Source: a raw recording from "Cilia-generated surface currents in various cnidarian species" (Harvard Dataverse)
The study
Live cnidarians of many groups (corals, anemones, corallimorpharians, zoanthids, octocorals, hydrozoans, scyphozoans, cubozoans, a staurozoan) were filmed after a concentrated suspension of fluorescent beads was applied, to trace any water movement along the body surface. There are usually three specimens or colonies per species, with no recorded treatments or controls.

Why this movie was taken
It is specimen #2 of Nausithoe punctata, a coronate scyphozoan with a tube-dwelling polyp and a medusa stage; the stage filmed is not recorded. Beads are 63-75 µm; when they were applied is not recorded. Single-view magnified colour video under red fluorescence lighting. Beads are bright dots, clumps or clouds, and discs when out of focus; glow enlarges them. Cilia are not labelled and no tissue stain is recorded; tints depend on lighting. Orientation and µm/pixel are unknown; other objects may be substrate, dish or tools. The round black border is the edge of the optics. 300 frames, 0.1668 s apart (one in 5 kept), cover 31.0 to 80.9 s of a 175 s video, an excerpt chosen for a steady view. Beads can also move by sinking, leftover flow or the animal's own movements, or stick in mucus; whole-view shifts and focus or brightness changes can come from the camera or operator.

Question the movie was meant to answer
Do beads move along this animal's surface, and if so where, in what direction and how?

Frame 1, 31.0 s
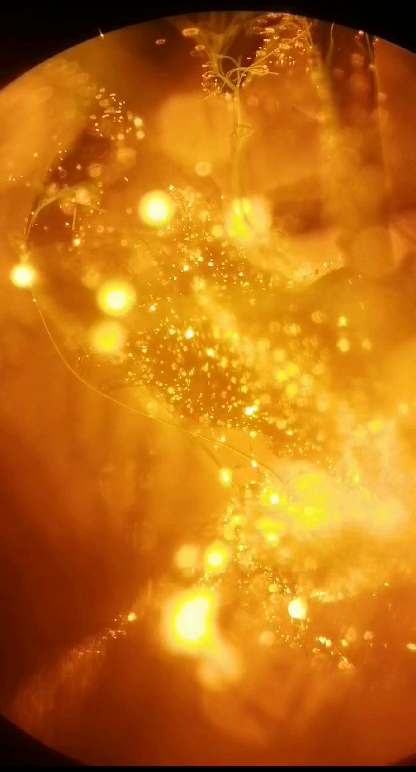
Nausithoe punctata is a coronate scyphozoan; where the polyp of a coronate is known, it lives in a firm periderm tube with a tentacle crown around an oral disc (PMC7658188), while the medusa swims by pulsing its bell. Its body wall is two epithelia around mesoglea, with stinging cells in the tentacles. Ciliated epithelial cells can move water and mucus over cnidarian surfaces, while muscle bends tentacles and closes the mouth or bell. The 63-75 µm beads test for such transport: ciliary currents should carry beads along consistent, repeatable paths near the tissue, whereas sinking, leftover flow or muscle contraction should not.

At this moment the surface is already loaded. A few large, bright beads or clumps lie on or near it, and many finer particles pepper the central mass; some could be held in mucus and others only passing above. A granular, finger-like process at its upper end could be a tentacle, which would suit a polyp. A tapering band of small specks reaches in from open water at the lower left; it could be a process or a stream of particles. The thin stalks ending in bare, looping branches with specks around them are a neighbour, perhaps a hydroid or a branching alga; I cannot see zooids, so I would not assume they pump water. One still frame shows no flow, so transport remains undetermined.

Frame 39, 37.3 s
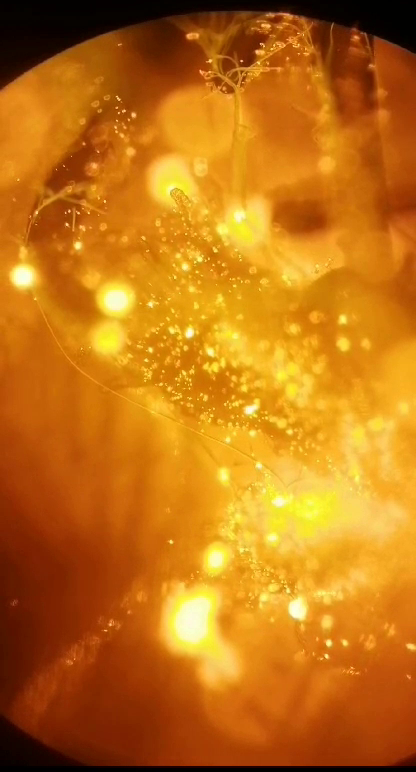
Water is streaming inward over this polyp, and many specks on its upper face move with it. Between 31 and 37 s dozens of fine specks cross the end bearing a granular finger, heading inward from the rim nearest the branched stalk, at roughly a quarter of the speed of particles in open water. Others cross from the opposite margin toward the same centre, while many specks farther down the body hold still. In open water, particles stream in beside the branched stalk, and the lower-left band also runs inward at full speed, so it is a particle stream and not a tentacle.

Convergence on an oral end is what feeding cilia could produce; in black corals ciliary flow carries particles toward the mouth and accelerates next to the tissue (PMC13319206). Here particles over the tissue are slower than those farther out, which also suits drag on leftover flow.

One large defocused bead or clump drifts the other way, by nearly its own glowing width in 6 s, growing as it leaves focus while neighbouring large beads stay put. It backlights a blunt, granular finger, probably a nematocyst-studded tentacle, whose tip barely moves, so I see no muscular bending pushing it.

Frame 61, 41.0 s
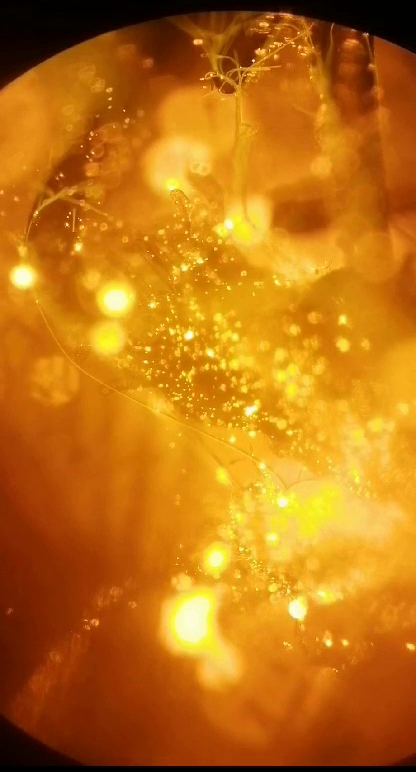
Water keeps flowing inward, both beside the animal and over its upper face. Fine specks continue to cross the tentacle-bearing end from the rim nearest the branched stalk, at about the same pace as before and still well below that of open water, while many specks on the body stay fixed. At about 39 s a defocused, granular particle, perhaps a bead clump, enters from open water. It travels steadily toward the central mass, covering roughly its own blurred width in under 2 s, while its disc broadens as it moves further out of focus. Both the stream beside the branched stalk and the lower-left stream persist, so this is a sustained current rather than one passing disturbance.

The slow large bead behind the granular finger continues its outward drift, spreading and dimming as it also shifts in depth; it may lie in a different layer of the flow. The finger, stalks and long curved thread hold their shape, and neighbouring beads stay put, so visible muscular bending or stalk contraction is not driving the flow. The specks crossing the upper end are in focus with the tissue, so transport close to the surface is now plausible; cilia could drive it, and so could leftover circulation passing over the polyp.

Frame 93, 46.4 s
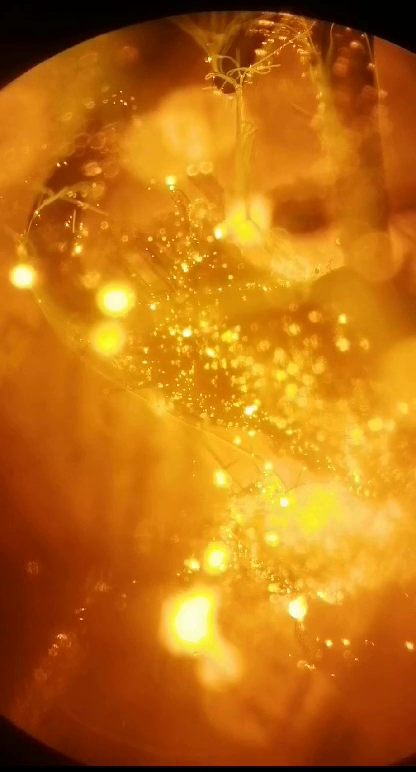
Water keeps moving inward, but over the polyp's upper face it is slowing. Fine specks still cross the tentacle-bearing end toward its centre, now at about three-quarters of their first pace, and the crossing from the opposite margin has weakened, while open-water particles have slowed less. Along the lower-left stream, specks advance toward the central mass in succession, and one group is traceable from about 43 to 46 s while nearby settled beads stay put. No tissue edge shows between groups, so this remains a stream of free particles. A repeated path and a steady heading fit any sustained current; the slackening near the tissue fits leftover circulation dying away at least as well as a ciliary pump.

Below the central mass, a compact bead creeps from the stream side toward the nearest settled bead from about 43 s, the first bead-like object seen moving close beside the attached clump. The granular particle that entered earlier continues inward and fades out of focus by about 43 s. The drifting bead behind the finger spreads into a dim halo, whereas a compact bead stays at the finger's tip with a smaller one beneath it, probably held by mucus or tentacle contact. The finger and curved thread blur without bending; focus may have shifted.

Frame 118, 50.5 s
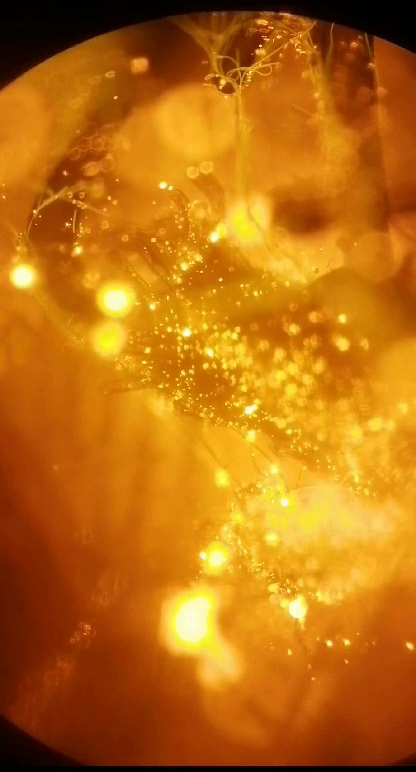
Water is drawing particles toward the polyp from more than one side, although the flow over its upper face has fallen to about half its first speed. Fine particles near the branched stalk pass inward beside it, a loose cluster from farther out spreads as it approaches, and a larger particle enters at about 49 s on a similar heading. The lower-left stream still runs at close to its original pace. Converging flow could be a pump, but water that slows near tissue while the outer stream holds up may equally be residual circulation losing speed beside a surface.

Two beads move close to the animal. A bright bead near the base of the branched stalk edges inward toward the tentacle-bearing end, and the compact bead below the central mass reaches the edge of the settled bead's glow. The bead at the granular finger's tip swings sideways around a smaller attached bead while the finger barely moves. A flexible mucus or nematocyst-thread tether pulled by flow could explain this. Another blunt finger sharpens at the mass's margin as the curved thread fades, consistent with refocusing. Several such fingers would suit a polyp's tentacle crown.

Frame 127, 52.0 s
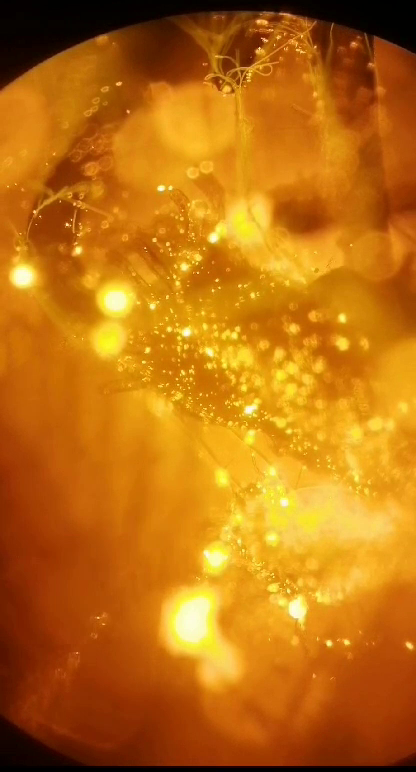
Particles keep moving toward the animal on two sides, so the inflow noted earlier persists. At the lower left, the leading knot of specks advances steadily by roughly its own width in 1.5 s, and a trailing group follows on the same heading, while the large settled beads stay fixed. The knot loosens as it goes, with its foremost specks pulling ahead, which would suit faster water nearer the mass, though refocusing may exaggerate the separation. The specks may be loosely bound by mucus.

On the upper side, the larger particle also continues inward, dimming as it leaves focus, and loose specks follow. Closer in, fine specks still creep across the polyp's tentacle-bearing end toward its centre, far more slowly than those in open water, and the bead below the central mass slides on over the edge of the settled bead's glow. At the fingertip, the larger of the two beads now lies out to the side of the smaller one. The fingers and branched stalks barely move, so bending does not drive this transport. Cilia remain plausible, but so does leftover circulation slowed by drag near the tissue.

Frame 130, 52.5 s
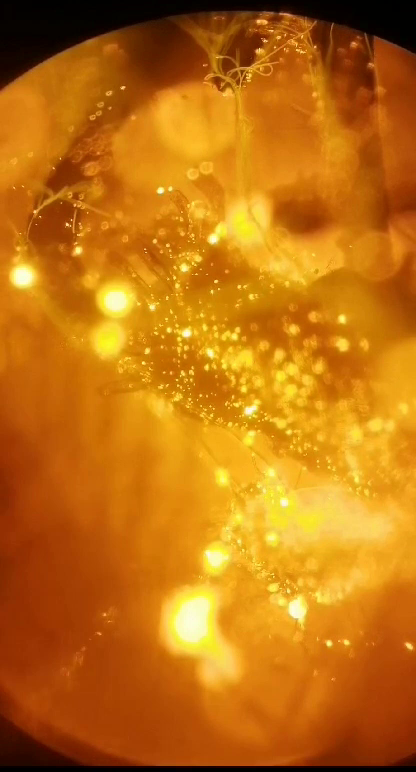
Water keeps carrying particles inward, and the stream at the lower left looks sheared. Over half a second the leading knot advances toward the central mass while the rearmost group covers less distance on the same heading, and the large settled bead beside them holds its place. This supports the earlier suggestion that the stream stretches as it approaches. The middle clump also changes outline and shows a short row of specks behind it, as a loose aggregate might when turning or being drawn out by shear, though slight refocusing could produce the same look. Mucus strands may bind these particles, but none are visible.

Beyond the branched stalk on the upper side, the loose chain of specks also shifts slightly inward, and fine specks over the polyp's tentacle-bearing end keep their slow inward drift. The bead hanging beside the fingertip and the bead below the central mass each move too little in this time to judge. The fingers and stalks show no clear bending. Ciliary pumping remains plausible, but so brief an interval cannot separate it from residual circulation.

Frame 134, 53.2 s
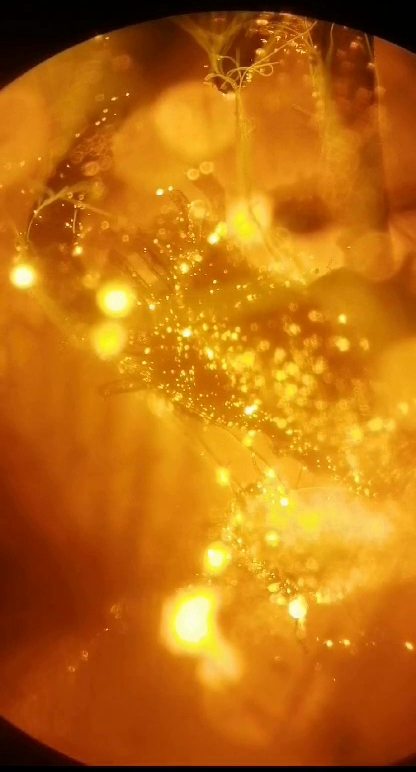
Water continues to carry both particle streams inward, but the lower-left stream now moves almost as a unit. Its leading, middle and trailing groups advance at similar rates over 0.7 s, and the middle clump, if anything, gains slightly on the leader. This weakens my earlier suggestion that faster water near the mass was stretching the stream. Its specks may be loosely bound by mucus, or may simply share a smooth, slow flow; no strand is visible. The leading knot and trailing groups change outline, perhaps by turning, but a slight focus change, which also sharpens the blunt fingers, could explain that.

On the upper side, the loose chain also drifts toward the mass, keeping its spacing, while more specks appear behind it. Over the polyp itself, fine specks continue to creep inward across the tentacle-bearing end, at a small fraction of the open-water speed. The large settled beads, fingers and stalks hold position, so bending or contraction is not visibly driving the inflow. Cilia, or residual circulation slowed near the tissue, remain possible.

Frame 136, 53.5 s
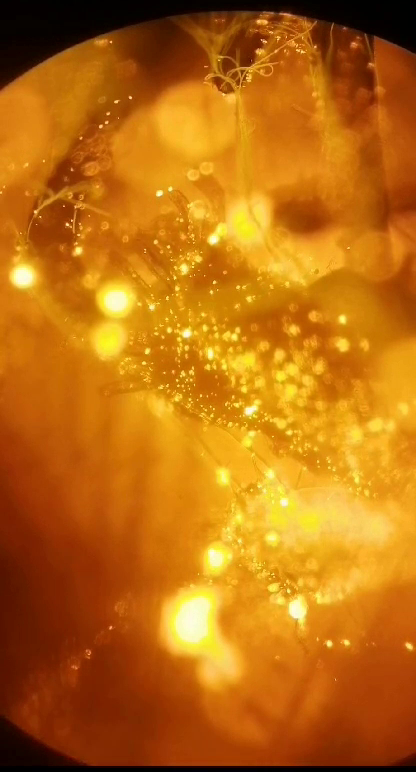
Water still carries the lower-left stream toward the central mass as a unit. Over 0.3 s its leading knot, middle specks and trailing groups all advance by nearly equal small steps, while the large bead beside them stays fixed. This again argues against the stretching I proposed earlier.

Faint granular material now shows in the gap behind the middle specks and around the trailing groups, moving along with them. The stream may therefore be a loose string of debris and particles held in thin mucus, which would keep its spacing as it drifts. A slight gain in sharpness could also have revealed it, and I see no definite strand.

On the upper side the loose chain also drifts slightly inward, keeping its order. At the fingertip, the larger of the two beads now hangs a little below its smaller neighbour, farther from it than before, so its tether may be stretching or failing under the flow. The fingers and stalks do not visibly bend. Both streams run in open water, while specks over the tentacle-bearing end drift inward much more slowly; cilia or residual circulation could drive either.

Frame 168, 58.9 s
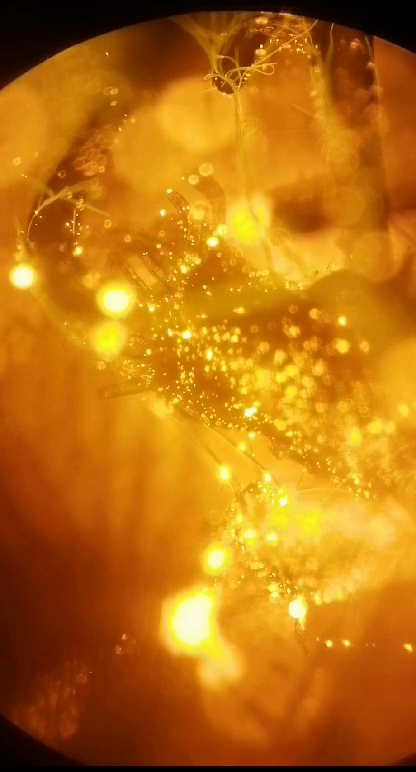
The polyp twitches, and beads now travel across it. From about 54.7 s its body and tentacles shift sideways together by most of a small bead's width, peak near 55.5 s, partly recover, shift again, and return abruptly at about 56.7 s, while settled beads and the branched stalk stay fixed. A muscular contraction of the polyp is the likely cause, though a nudge to its tube is possible; inflow does not depend on it.

About then the larger bead at the fingertip separates from its small neighbour, which stays behind, and moves inward over the tentacle crown by about two of its own widths by 58.9 s. This is surface-directed bead motion, though I cannot tell contact from a path just above tissue.

Below the central mass, the bead that had been approaching the settled bead emerges past it at about 56 s and continues inward beside attached particles, faster than before. In open water the lower-left leaders fade near the large bead while followers change arrangement, briefly forming a loose foursome before closing up, which weakens my idea of a mucus string. Cilia, tentacle mucus or water sweeping over the polyp could each carry the two beads.

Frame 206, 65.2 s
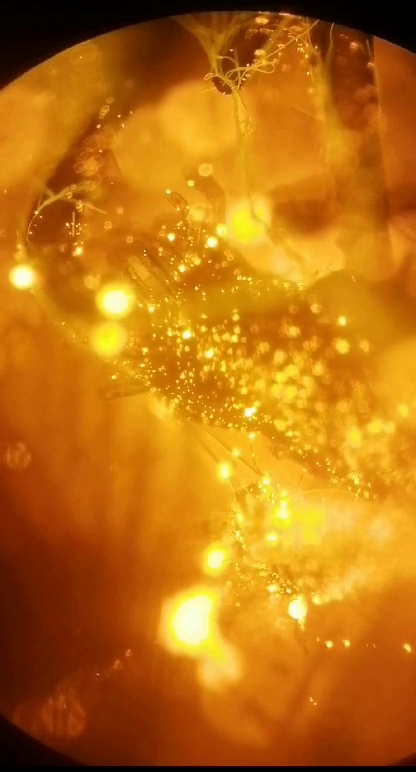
Beads are now being carried over the polyp along continuous paths. The bead that left the fingertip moves steadily inward across the tentacle crown, by about three of its own widths since 58.9 s, while the small bead still on that tip stays put. Below the central mass, the bead that passed the settled bead continues inward over the bead-covered clump, slows, and halts against its brighter cluster by about 65 s; it can be followed throughout, so this is one travelling bead and not a chance overlap. Slow ciliary or mucus transport would produce such paths, but so would weak water flow slowed by drag beside the tissue, and contact is not shown.

In open water, a fresh group of specks follows the lower-left route from about 60 s, a larger granular aggregate enters at 64 s, and another particle reaches the branched stalk. Yet particles beside the stalk now travel at little more than half their first speed and are fewer, and specks over the tentacle-bearing end are slower still. A decline in several places at once favours circulation running down over a steady pump. The body is steady again, and I see no further contraction or clear bending.

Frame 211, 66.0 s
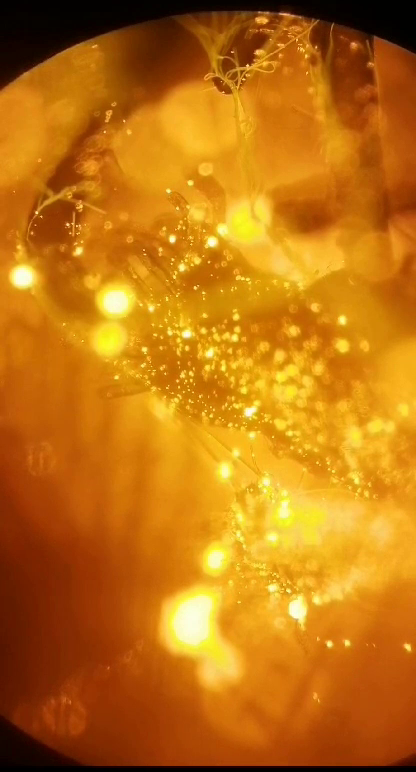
Water is still carrying material toward the animal, but not at one speed. The larger granular aggregate coming in from open water travels faster than the lower-left specks over this 0.8 s. Such a difference would arise if the aggregate rides farther from a drag-producing surface, or at another depth in a sheared current; its changing blur shows only that it lies out of focus. The lower-left leaders and the bright speck behind them advance by nearly equal steps and keep their spacing, so flow within that stream is locally uniform. Specks beyond the branched stalk also drift inward.

On the polyp, the bead from the fingertip keeps moving inward over the tentacle crown, but more slowly than before. Fine specks across the oral end also creep toward its centre. The bead that crossed the clump below now rests among its neighbours, and many beads on the body hold place, so movement is confined to some beads and specks and is not a drift of the whole surface. Cilia could produce this patchiness, as could adhesion holding some beads while weak water flow carries others.

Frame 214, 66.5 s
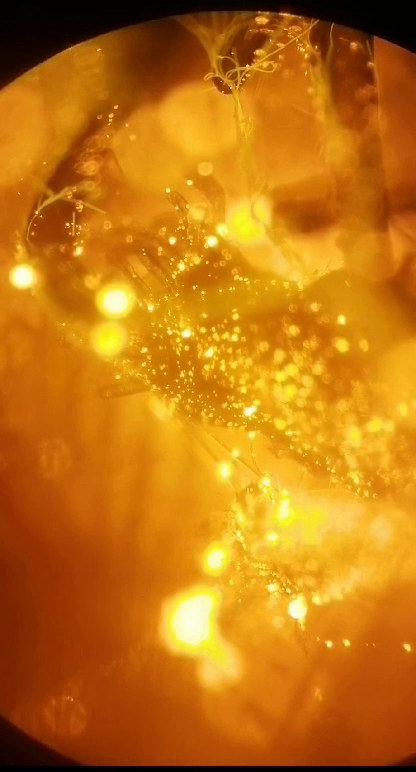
Water still carries both particle streams toward the animal over this half second. The granular aggregate from open water continues inward, while the bright cluster trailing the lower-left stream moves only slightly. The large settled beads stay fixed, so the whole view is not shifting. Faster and slower paths therefore coexist, as expected of a sheared current with slower water near a surface or at another depth; this does not reveal the driver.

The lower-left leaders become pale and diffuse, making their advance hard to measure. As the blunt fingers sharpen slightly at the same time, a small focus change probably explains the fading; neither capture by the animal nor dispersal is needed. The fingers and stalks show no clear bending. Beads on the body hold place, but the bead crossing the tentacle crown and the fine specks over the oral end keep creeping inward, so near-surface transport continues at a slow pace. Ciliary action or residual circulation remains possible.

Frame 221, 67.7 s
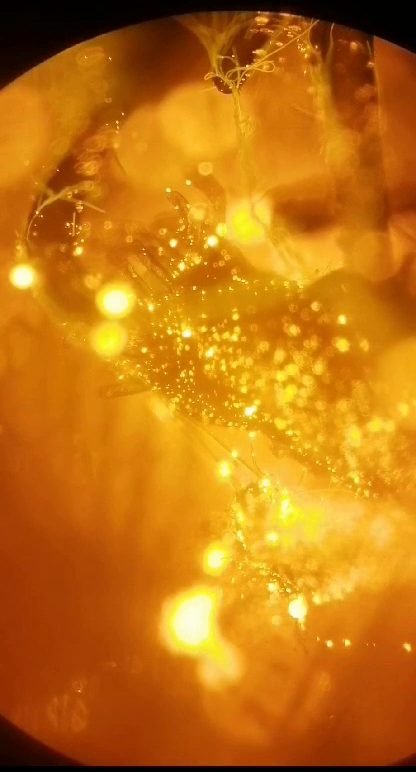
Water is still carrying separate particles inward on at least three courses, but the supply is thinning. The loose chain beyond the branched stalk drifts toward the animal and draws into a more nearly single file, as separate specks would in a converging or sheared flow. Farther out, another granular, defocused particle comes into view behind it. Particles on this side now move at about half the speed seen in the first seconds, and fewer are in transit.

At the lower left, the bright cluster and the faint particles ahead of it advance by similar small steps over 1.2 s. The earlier granular aggregate outruns it, then becomes indistinguishable from the background by about 67.5 s, probably by moving deeper out of focus; it is still well short of the animal, so capture is unlikely.

On the polyp, the bead from the fingertip edges farther inward over the crown and fine specks creep toward the oral centre, while many beads on the body stay put. A flow that weakens both in open water and near tissue looks more like residual circulation running down than a steady pump, though cilia may still contribute close to the surface.

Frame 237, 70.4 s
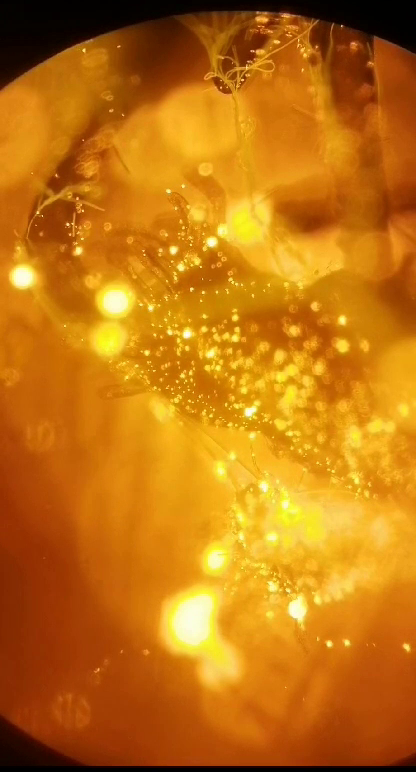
Water keeps carrying particles toward the animal, and small specks in the lower-left stream change order and depth as they go. The trailing cluster advances somewhat farther than the leader over 2.7 s, narrowing the gap, and it draws out into at least two specks. The leader sharpens from a pale disc to a bright point as the settled beads hold both focus and place, so it probably rose or sank into the focal plane. Unequal speeds and depth shifts fit loose particles in a weakly sheared current, not a mucus string. Some "granular aggregates" may likewise be single particles whose texture comes from defocus.

Between the two streams, a new defocused particle enters from open water at about 69 s and moves inward by nearly its own width, while a ribbed disc lower down barely advances. The inflow is therefore broad but uneven.

Over the polyp, the bead from the fingertip moves inward by most of its own width toward the tentacle bases, and a second bead begins to approach the same fingertip from a neighbouring tentacle. The fingers show no clear bending, so they are not carrying these beads. Cilia on the tentacles, or weak flow across the crown, remain possible.

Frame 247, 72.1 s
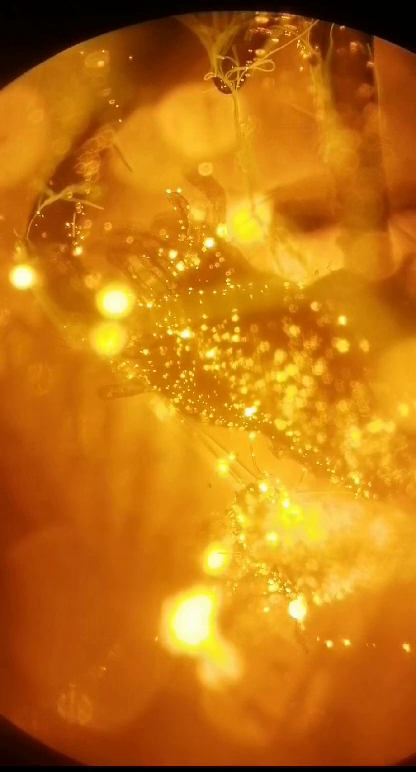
Water in the lower-left stream is slowing and spreading into layers beside the large settled bead. The leading speck creeps to the edge of that bead's glow, its course bending along the margin, and covers less distance than the foremost trailing speck. Viscous drag would slow and deflect water near a fixed object like this, though a depth difference could mimic it. The trailing cluster also splits: its front part blurs as it runs ahead, while its rear part lags and sharpens to a point. These are loose particles at different depths in sheared flow, which strengthens the case against a mucus string.

Farther up, a faint defocused particle continues inward from open water. A huge pale disc sweeps outward much faster while settled beads stay put; a very defocused bead near the lens or shifting light could cause it, so I do not count it as counterflow.

On the polyp, the first bead creeps farther down the crown toward the tentacle bases, and the second reaches the granular finger's tip. Two beads taking much the same route suggests a repeatable inward path over the tentacles. The fingers show no clear bending, so cilia or flow over the crown are better candidates than muscle.

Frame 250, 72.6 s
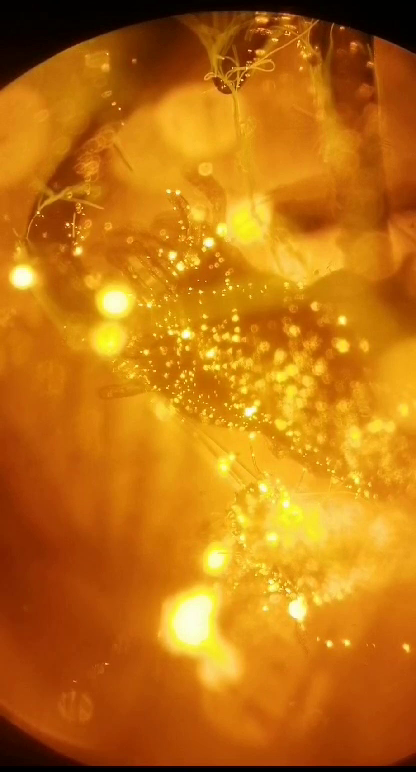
Water keeps carrying the lower-left particles toward the animal, slowly and not all at one pace. Over half a second the leading speck slides along the edge of the large settled bead's glow and begins to merge with it, while the bright trailing speck and a small point farther back take similarly small steps. The blurred particle ahead of the bright speck goes farther, so it probably rides in a faster layer. The leader's merging probably means it is passing in front of or behind the glow; it does not show sticking.

The ribbed disc beside the rear point shifts too little in this time to separate from rest; it may be a defocused bead in slow water. The huge pale disc glides on outward and fades, which explains the darkening here without any biological change.

The fingers and stalks show no clear bending, and many beads on the body hold place. The two beads on the tentacle crown are still on their inward paths, though half a second adds little to either. Cilia or residual circulation remain possible drivers.

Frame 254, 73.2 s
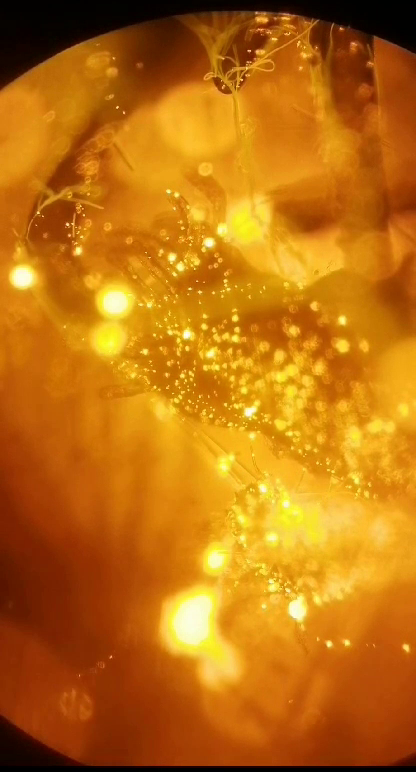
Water in the lower-left stream still flows toward the animal, and its particles separate by speed. The bright speck and the small point behind it keep their spacing as they advance by equal, steady steps. The blurred particle ahead of them travels roughly twice as far in the same 0.7 s. Because it is also out of focus, it probably rides at another depth in a sheared current, where water farther from a drag-producing surface moves faster. The faint clump between the bright speck and rear point lags slightly, and more granular material becomes visible behind it, possibly through sharper focus. The former leader is lost in the settled bead's glow, so its fate is unknown.

Beyond the branched stalk, the loose chain also drifts slightly inward. On the polyp, the second bead edges inward along the granular finger from its tip, and the first nears the tentacle bases, while the finger itself sharpens without clear bending. Beads farther down the body stay put. Transport over the tentacles therefore needs no visible muscular action; ciliary driving is possible but not shown.

